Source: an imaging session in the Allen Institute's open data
# Early cells, late cells and changes the mouse ignored: deep visual cortex on a day of little licking

In this patch of deep primary visual cortex, up to a third of the cells that clearly signal a picture do so after the picture has gone. These late cells differ from their prompt neighbours in more than timing. They go on firing now and then in front of a blank screen, when the prompt cells fall almost silent, and their responses keep growing with running speed after the others have levelled off.

The mouse supplied a second surprise. It had been trained to lick when one picture was replaced by another, and on this day it let nine changes in ten go by. Yet it often braked at a change, and by a strikingly one-way rule: it usually braked when one particular picture was replaced, and hardly ever when that picture arrived. The cortex recorded here responded well in both directions.

## The circuit and the experiment

Primary visual cortex receives the eye's signals through the thalamus and reworks them in a dense network of excitatory and inhibitory neurons. Its deep layers pass the result to other cortical areas and to subcortical structures that guide movement. The 114 excitatory neurons followed here lay 375 µm down, roughly where layer 4 gives way to layer 5. They carried the calcium indicator GCaMP6f, which brightens when a cell fires, and were imaged 31 times a second. Cells that never fired would have gone uncounted. Response sizes are given as percentage increases in fluorescence.

The mouse, a four-month-old female, was head-fixed on a running disc. For an hour she saw natural pictures flashed for 250 ms, with 500 ms of grey between them. One picture repeated until it was replaced by another from a set of eight, known to her from 20 earlier sessions. A prompt lick after a change earned water. About one flash in 25 was left out. Five minutes of blank grey came before and after the task, followed by ten showings of a 30-second film. She ran during 70% of the flashes and stood still during 21%.

All measurements below come from this one session. Other work is cited where it is used, and the mechanisms are interpretations.

## 1. One set of cells reports the picture, another its aftermath

Half the cells, 57 of 114, had a clear picture preference, meaning selectivity beyond chance and an average response above 3% (a 2% cut-off gives 70 cells, and 5% gives 40). They were narrowly tuned: 41 of the 57 responded at more than half strength to only one of the eight pictures.

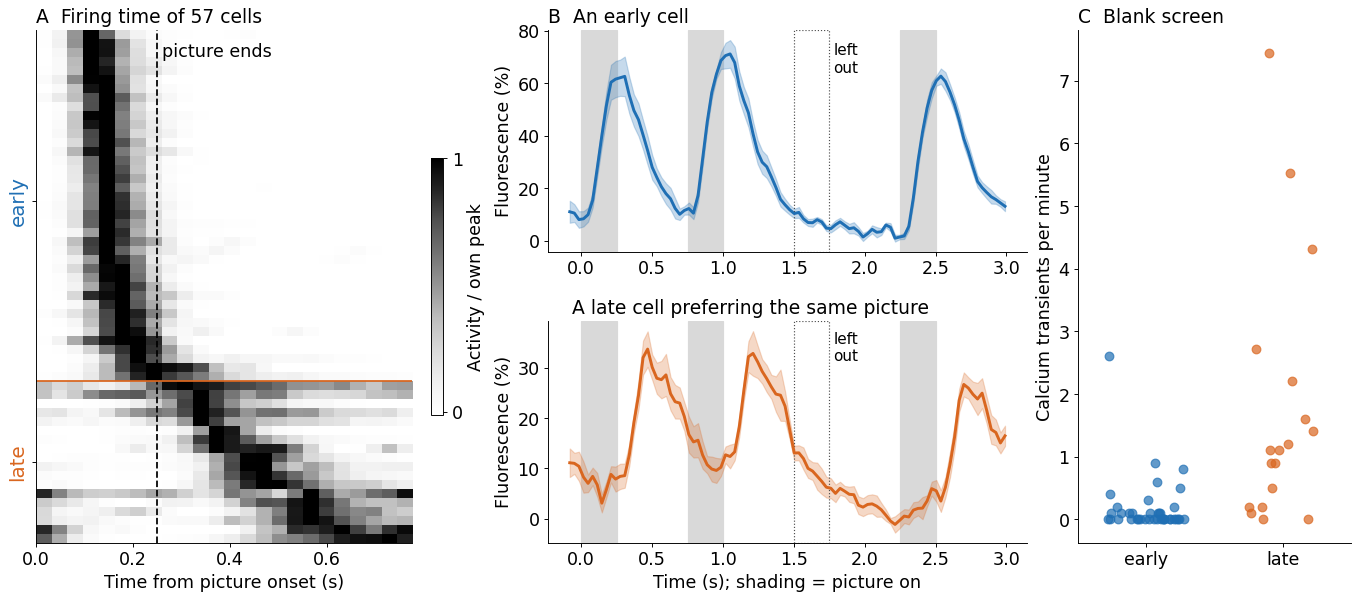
These cells divided by timing (panel A). The 39 early cells began responding about 80 ms after the picture appeared and peaked at a median of 145 ms. The 18 late cells did most of their firing in the grey interval. Their peaks were spread from about 310 to 730 ms, with a median of 470 ms, so together they covered most of the gap. Every cell fell in the same class in both halves of the hour, although the classes may be the ends of a continuum. Late cells made up roughly a fifth to a third of the total, depending on how a response was defined.

Early cells were the more dependable. During running, the typical one gave a detectable response to 74% of the flashes of its picture, and 15 did so on more than 90%. The typical late cell managed 20%, although small responses would have been missed.

Late cells nevertheless kept the picture's identity partly available. From their firing in the last 350 ms of the gap, the preceding picture could be named on 40% of held-out flashes during running, against 12.5% by chance. Early cells allowed only 16% in the same interval. The trace was uneven: about half the late cells preferred one of just two pictures, and the two strongest cells alone allowed 29%.

It was also brief. When a flash was left out, late cells did not fire on schedule as if they expected it (panel B shows one example), and the picture could no longer be read from the population by about 1.2 s after its last onset. Only four of the 114 cells increased their activity during an omission, all weakly.

The late cells with the shortest delays are probably responding to the picture's disappearance, which is itself a change in local contrast. The slower ones may be rebounding from inhibition, or resuming activity that the picture interrupts. A delayed, stimulus-selective reactivation after brief flashes is known from the upper layers of mouse visual cortex (Funayama and colleagues, 2015, PLoS Biology). Here the early and late phases were largely carried by different cells. Because every flash lasted the same time, this experiment cannot tell a response to the picture's end from a delayed response to its start.

## 2. Late cells keep some activity when there is nothing to see

During the task the two classes produced large calcium transients at similar rates, on average 6.4 per minute in early cells and 5.3 in late cells. The blank screen separated them (panel C above). Early cells dropped to 0.19 per minute, and 22 of the 39 produced none in ten minutes. Late cells dropped only to 1.75 per minute, nine times as many, and just two of the 18 were silent. Three cells supplied over half of these transients, and the typical late cell gave about one a minute.

Any cell that fires on grey would tend to be classed as late, since the gap is grey too. But the difference was about as large for the dozen late cells that peaked within roughly a quarter of a second of the picture's end.

The picture patterns left no detectable mark on spontaneous activity. Cells that preferred the same picture were no more correlated on the blank screen than cells with different preferences (0.012 against 0.011). This is a weak test, because the cells making up most of each picture's pattern were hardly firing, and patterns made of isolated spikes could have escaped detection.

A plausible reading is that early cells rest far below threshold and need a well-matched input, whereas late cells sit close enough to threshold for background input or a rebound to make them fire. They could be different kinds of projection neuron, but that is a guess. The two classes were intermingled and did not differ detectably in size.

## 3. Running switches early cells up and grades late cells

Of the 57 cells, 56 responded more strongly to their picture when the mouse ran. With the mouse standing still, the typical early cell gave 41% of its running response and the typical late cell 20%.

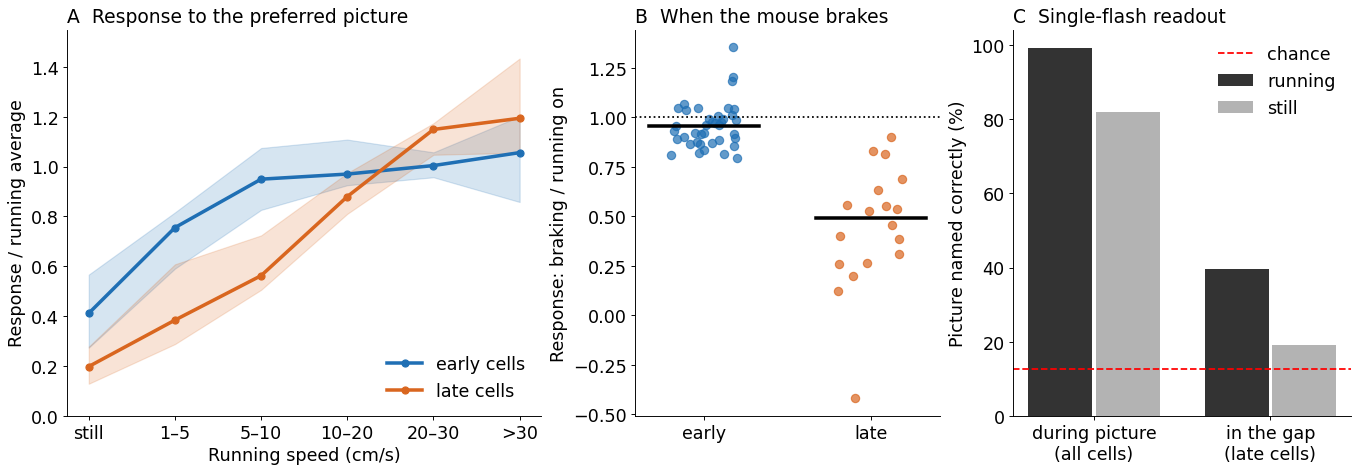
The two classes followed speed differently (panel A). Early cells had reached 95% of their average running response at a slow 5–10 cm/s and gained little beyond it. This was unlikely to be a ceiling in the indicator, since weak and strong early cells levelled off alike. Late cells were at only 56% at that speed and climbed to 119% above 30 cm/s. Sixteen of the 18 responded more at the fastest speeds than at 5–10 cm/s. The gap between classes at standstill is less secure than this difference in shape, as it was not significant when only large firing events were counted.

Late responses also followed movement quickly. On repeated flashes where the mouse abruptly lost more than half her speed, all 18 late cells responded less, typically by half (panel B). Early responses to the same flashes were 96% of normal, partly because they were nearly over before she slowed, and on the next flash they retained 86%. This is roughly what the two speed curves predict. She typically slowed from 17 cm/s to 5–7 cm/s, a range over which late responses fall steeply and early ones barely change.

The change in gain mattered for what the circuit could convey (panel C). The whole population identified the picture on 99% of single flashes during running and 82% during stillness. The late cells' trace in the gap fell from 40% to 19%.

Running and stillness differed in other ways too, but these explained little. Comparing flashes matched for eye position, sideways displacement of the brain or time in the session left early responses in stillness at 39–46% of their running size. Matching pupil size raised that to 53%, so arousal may account for a part. Vertical movement of the brain was not measured, but the cells' resting brightness typically differed by less than 1% between the two states. Running had no consistent effect on the blank screen, which suggests that it mainly amplifies visual drive.

Locomotion is well known to boost responses in this area, although a simple explanation by release from inhibition has been challenged (Pakan and colleagues, 2016, eLife). One speed-related input could produce both curves, if a little of it is enough for strongly driven early cells while late cells near threshold benefit from every increase. The two classes could equally receive different inputs.

## 4. Preferences are scattered and stable, and cells driven together fluctuate together

Cells preferring the same picture did not form spatial clusters. They lay 141 µm apart on average, against 144 µm expected by chance. Their preferences were stable: 36 of 39 early cells and 14 of 18 late cells preferred the same picture in the first and last 20 minutes. Only seven of the 57 changed their response strength more than twofold.

Early cells preferring the same picture waxed and waned together from one flash of it to the next, with an average correlation of 0.28 across 93 pairs. About two thirds of that coupling reflected the animal's state. Within running periods, and with speed, pupil, gaze, brain movement and drift accounted for, 0.09 remained.

This remainder did not mark out special partnerships. Pairs with different favourites averaged only 0.007, but usually one of the two was silent. When a picture drove both above 3%, they too correlated at about 0.09. Conversely, cells with the same favourite were essentially uncorrelated during the other seven pictures. What mattered was being driven at the same moment.

Under the same conditions, late cells sharing a picture were coupled to a similar degree (0.10), whereas an early and a late cell sharing a picture were barely coupled at all (0.015). So a strong early volley did not predict a strong late one a few hundred milliseconds afterwards, which argues against the late cells simply echoing their early neighbours.

Neurons with similar responses are preferentially connected in mouse visual cortex (Ding and colleagues, 2025, Nature), but these correlations do not require such wiring. A brief fluctuation in shared input or gain, visible only in whichever cells are above threshold, would be enough.

## 5. A change recruits the weak responders

As expected in this task, a newly changed picture evoked more activity than a repeated one. Summed over cells, the response during running was about 1.6 times the settled level reached from the fifth flash onward. Most of the excess was gone by the second flash.

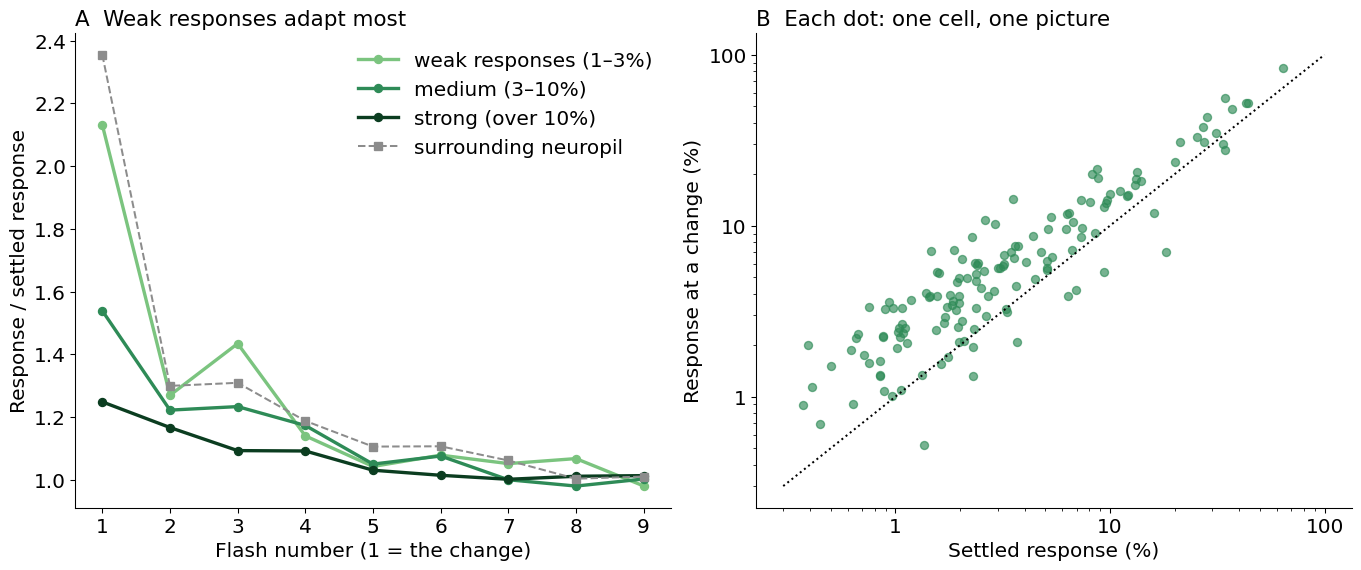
In proportion, the boost was very uneven (panel A). The 28 strongest pairings of cell and picture, which belonged to just 20 cells, supplied three quarters of the settled response, and were only 1.25 times as large at a change. The 86 weak pairings were 2.1 times as large, although in absolute terms each gained less, about 1.6 percentage points against 6.5. The neuropil, the surrounding mesh of axons and dendrites, responded 2.4 times as strongly. The number of cells responding above 3% to a picture rose from about 8 on repeats to 14 or 15 at a change, though an even boost would have produced over half of that rise.

Stray light from the neuropil is unlikely to explain the weak responses' boost, which stayed near twofold when considerably more of that light was subtracted. Allowing for calcium left over from the previous flash lowered the ratios to 1.1 for strong responses and 1.9 for weak ones. Saturation of the indicator could hide some of the strongest responses' gain. Adaptation was not universal, either: seven of the 39 early cells responded less at the change than after repetition.

Repetition therefore seems to pare the representation down to a small, dependable core. A threshold would do this naturally. If repetition weakens the input somewhat, well-matched cells keep firing while marginal ones drop out. Short-term synaptic depression has been proposed as the memory that supports this task (Hu and colleagues, 2021, PLoS Computational Biology). It fits these observations, although added inhibition would fit too.

## 6. The mouse's reaction was one-way, and the local response did not explain it

The mouse licked in time for 32 of 332 changes, and for none of 48 sham changes. Her legs showed that she registered many more. When she was running, she braked, losing more than half her speed, at 42% of changes. That included 82 of the 233 running changes scored as misses. She braked at only 8% of ordinary repeats. The slowing was detectable 150 ms after the change, whereas her successful licks came at about 560 ms.

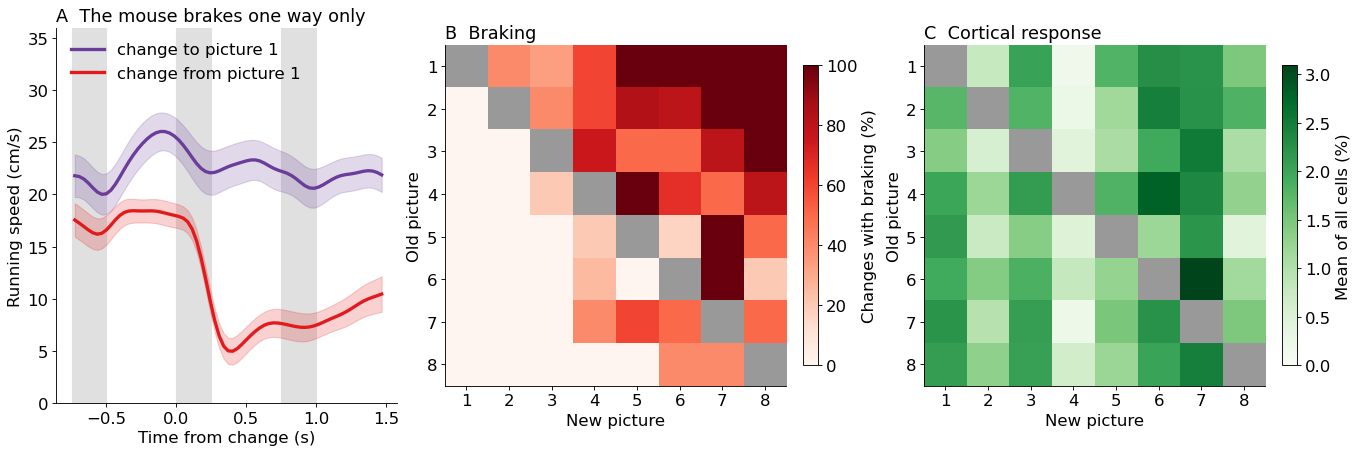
Braking depended on the direction of the change. The figure numbers the pictures by their rank in her behaviour, so picture 1 is the most extreme case. She braked at 25 of 32 changes away from it and at none of 28 changes to it (panel A), or up to five if the slowing is measured at other moments. Licks agreed: 12 of 42 changes away from it, and none of 41 to it.

A single ranking of the eight pictures captured much of her behaviour (panel B). With the ranking taken from one half of the session and tested on the other, she braked at 70% of changes up the ranking and 12% of changes down it. She also cruised more slowly while pictures 1 to 4 were repeating, at 17–19 cm/s against 21–25 cm/s for the rest, which is why the curves in panel A start apart. The contrast in braking held at matched running speeds. She behaved as if she were watching for an increase in some quantity, more than for difference as such.

That quantity was not the total activity of these cells (panel C). Changes to picture 1, which she all but ignored, raised the average cell's fluorescence by 1.9%. Changes away from it raised it by 1.5%. Picture 4 drove this patch least, at 0.4%, yet made her brake 41% of the time. Across all 56 kinds of change, cortical response and braking were only weakly related (rank correlation 0.21, not significant).

The information she failed to act on was present. The population identified the new picture on 96% of missed changes. A readout trained to tell changes from repeats flagged 25 of the 28 ignored changes to picture 1, while wrongly flagging 31% of repeats.

One result points the other way. With the pictures involved taken into account, the cells responded about 16% more on changes that drew a lick, a marginal effect, and the neuropil about 16% more on changes that drew braking. Both measurements overlap the start of movement, so cause and effect are uncertain. However, braking at ordinary repeats brought no such rise in the neuropil, so a stronger cortical response may have helped tip individual decisions.

Asymmetric detection of picture changes is known in this task, and a model with depressing synapses partly reproduces it (Hu and colleagues, 2021). In this mouse the asymmetry was strong, and the size of the local response did not account for it. She may have relied on another part of the visual field, or downstream circuits may weight some cells far more than others. Her reluctance to lick may have exposed a bias that an eager mouse would hide.

## 7. Much of the quiet half answered to the film

The 57 cells with no clear picture response were not simply unresponsive. The film drove 34 of them reliably, at particular moments that recurred across showings. It drove almost the same number of picture-selective cells, 37 of 57. A cell's best picture response said nothing about its best film response (rank correlation −0.01). Together, eight pictures and 30 seconds of film engaged 91 of the 114 cells.

Running amplified film responses as well. In 67 of 69 cells that could be compared, the peak response was smaller when the mouse was still, typically 43% of its running size. The gain was therefore not confined to the trained pictures or to the rewarded task.

The likely reason for the sparse picture responses is that each cell needs a particular arrangement of contrast or motion in its own small part of the visual field, and eight still pictures seldom supply it. In this patch, the stimulus largely decided which cells fired, while repetition and the animal's movement set how many joined in and how strongly.

